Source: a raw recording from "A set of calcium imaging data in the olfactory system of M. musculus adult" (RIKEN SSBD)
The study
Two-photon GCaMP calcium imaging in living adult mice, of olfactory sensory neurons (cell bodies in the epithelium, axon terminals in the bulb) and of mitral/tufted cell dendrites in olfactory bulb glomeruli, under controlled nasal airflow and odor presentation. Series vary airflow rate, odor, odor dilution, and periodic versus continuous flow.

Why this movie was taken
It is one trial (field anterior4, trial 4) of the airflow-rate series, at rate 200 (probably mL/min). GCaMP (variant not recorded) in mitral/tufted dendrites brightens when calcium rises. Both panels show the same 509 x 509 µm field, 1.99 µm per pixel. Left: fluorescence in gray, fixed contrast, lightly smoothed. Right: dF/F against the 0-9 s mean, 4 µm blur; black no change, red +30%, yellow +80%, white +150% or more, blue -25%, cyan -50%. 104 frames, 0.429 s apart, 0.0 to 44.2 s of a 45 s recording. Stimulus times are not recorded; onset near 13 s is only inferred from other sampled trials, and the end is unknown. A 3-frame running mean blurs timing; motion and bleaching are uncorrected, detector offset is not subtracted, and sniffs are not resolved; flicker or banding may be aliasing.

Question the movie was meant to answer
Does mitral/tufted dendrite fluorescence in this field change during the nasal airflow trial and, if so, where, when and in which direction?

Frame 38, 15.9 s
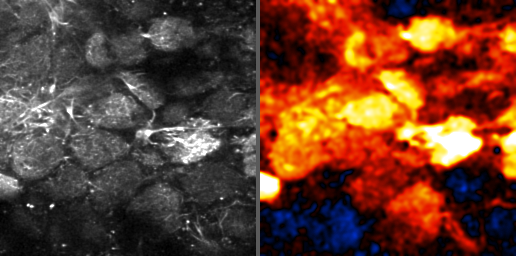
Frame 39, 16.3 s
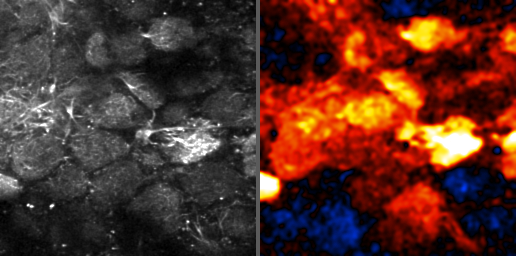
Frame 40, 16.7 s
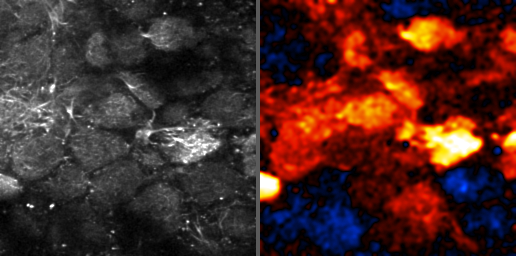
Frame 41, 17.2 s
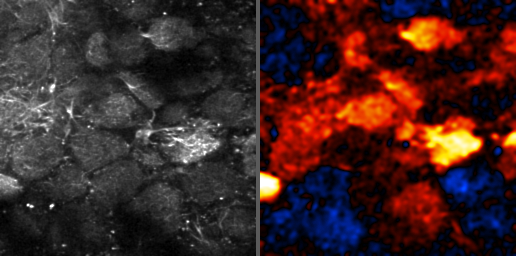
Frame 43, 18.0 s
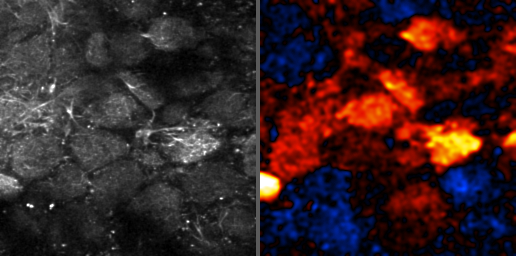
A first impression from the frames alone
Suppression during the response reverses into a rise lasting over 15 s. Frames: both tufts sit below baseline while neighbours are active, turn as the driven tufts collapse near 24.5 s, rise to about 15-20% between 27 and 30 s, and fade until about 42 s. The notes record the same reversal in a repeat trial. The slow time course is far longer than indicator decay in this field (half or more lost within 1 s). Inference: rebound after inhibition, return of tonic input with overshoot, a receptor-neuron off response, or slow central feedback.

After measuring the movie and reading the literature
Silenced glomeruli brighten for seconds after airflow response
In one mouse's smell centre, two clusters of nerve branches that dimmed while their neighbours answered an airflow trial rose above their starting level when the neighbours switched off, and faded over about 10 to 20 seconds, in both trials available.

What cannot be tested comes first. There is no stimulus clock, no trial without airflow, no duration series, no axon-terminal movie of this field and no drug. The cause of the effect below is therefore open, and the end of airflow near 24 s is inferred from the driven glomeruli.

Most glomeruli in this field brighten when the response starts at about 13 s, and the strongest stay bright until about 24 s. Two dim glomeruli at lower left go below baseline instead for most of that time. The corner one averages -18% (trial 4) and -25% (trial 3) at 18-23 s, then +39% and +36% at 27-34 s. Its larger neighbour goes from -21% and -13% to +22% and +24%. An unknown black level inflates these gray-panel figures; the colour panel suggests rises of about 9-14%. Both leave suppression at 24.0-24.5 s, as driven glomeruli fall to half. Half the peak is lost only at 34-35 s, or 42.5 s for the neighbour in trial 3. Driven glomeruli fall in 1.3-2.6 s, so slow indicator decay does not explain the duration.

The rise survives moved ROIs and a later baseline, which shrinks it to about 30% and 20%. Drift is at most a quarter pixel, fine structure and puncta persist, and the dark gap between the two stays flat. Running averaging and fixed display scaling can change timing by about a second and the size, not the sign or a 10-20 s course. Axial motion is unlikely but not excluded by one plane.

Two of 22 ROIs do this in both trials; a third did in one. All were suppressed beforehand in those trials, and none of the 13 to 15 unsuppressed ROIs rebounded, but most suppressed ROIs did not either, including one suppressed as deeply. An initial correlation between depth and rebound failed when I removed the shared denominator or the two glomeruli, and I dropped it. A tile null was also failed in trial 3. So 'rebound after suppression' describes these two glomeruli; it is not shown to be a rule.

The nearest opened paper, PMC3578271, reports inhibited juxtaglomerular neurons rebounding at odor offset, 4 of 7, and rare glomerular OFF responses. PMC8059884 links suppressed mitral/tufted calcium to reduced glutamate input, keeping an inherited origin alive. Left as new, within the passages I read, are the 10-20 s duration, airflow and mitral/tufted tufts. The likely source paper (Iwata et al. 2017, inferred) was not readable. This is a reproducible but small new case of a known kind, from one field.

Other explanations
1. Off response inherited from receptor-neuron input, about 20%. For: suppressed mitral/tufted calcium is nearly always accompanied by suppressed glutamate in PMC8059884. Against: nothing measured here; untested.
2. Slow central, neuromodulatory, arousal or breathing change at stimulus end, about 13%. For: sniff bursts at odor offset can look like responses in awake mice (PMC3610170); slow decay. Against: it would have to reach two or three glomeruli while most stay below baseline.
3. Spontaneous slow activity coinciding with offset, about 5%. For: patches brighten elsewhere without an evident event, and the trial 3 corner rises again at 44 s. Against: same two glomeruli, same second, 2 of 2 trials.
4. Axial motion or blood-volume change, about 5%. For: fine structure is slightly less correlated than the null, and a 0.2 px lateral shift begins near 16-17 s and partly reverses. Against: glomerular borders, stable puncta, flat gap. One plane cannot exclude axial motion.
5. Display, averaging or baseline artefact, about 2%. The black level and baseline window change the size, not the sign; the 3-frame running mean (about 1.3 s) can blur timing but not make a 10-20 s rise.

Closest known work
PMC3578271 (passages opened): nearest. Mouse juxtaglomerular neurons in vivo; inhibited neurons resumed firing at odor offset, 4 of 7 rebounding above the prestimulus rate; OFF calcium responses follow stimulus end; of responding glomerular regions 2% were OFF and 11% inhibited. Differs: odor, typically 2 s pulses, juxtaglomerular cells rather than mitral/tufted tufts; no 10-20 s rebound in the passages read. Left as new: the long duration, the airflow stimulus, and the mitral/tufted label.
PMC8059884 (passages opened): suppressed and biphasic glutamate and calcium signals at mitral/tufted dendrites, some slow returns after offset; odor, 2-4 s; no overshoot after suppression in the passages read. It cites Balu and Strowbridge 2007 on mitral rebound discharges (not opened).
PMC11908152 (passages opened): awake mitral/tufted glomeruli suppressed by odor, more so as field excitation grows; no rebound in the passages read.
PMC3610170 (passages opened): offset responses from sniff bursts in awake mice.
PMC13116878 (passages opened): airflow drives glomeruli and basal activity differs among them; no post-airflow rebound in the passages read.
PMC3027679 (passages opened): flow rate reshapes rat bulb activity; no rebound in the passages read.
PMC5719977 and PMC4219419 (passages opened): nothing matching in the passages read.

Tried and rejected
Drift: at most 0.25 px. Duplicated or spliced frames: none. Focus change: texture, puncta and dark-gap controls argue against it but cannot exclude it. Bleaching: most of the field drifts the other way. Spontaneous fluctuation: largest pre-stimulus 3-s means are 4 or more times smaller than the rebound mean. Depth of suppression predicting rebound: seen in relative units, fails in absolute units, without the two glomeruli, with another baseline, and tile-wise; dropped. Third rebounding glomerulus (176,215): 1 of 2 trials only. Tile null: useful in trial 4 (11 tiles exceed it) but in trial 3 no rebound tile exceeds the noisiest null tile, the null range being inflated, probably by residual misregistration of bright structure at left (cause inferred). Rebound-map correlation between trials 0.70, against 0.98 for suppression and 0.36 for the null.

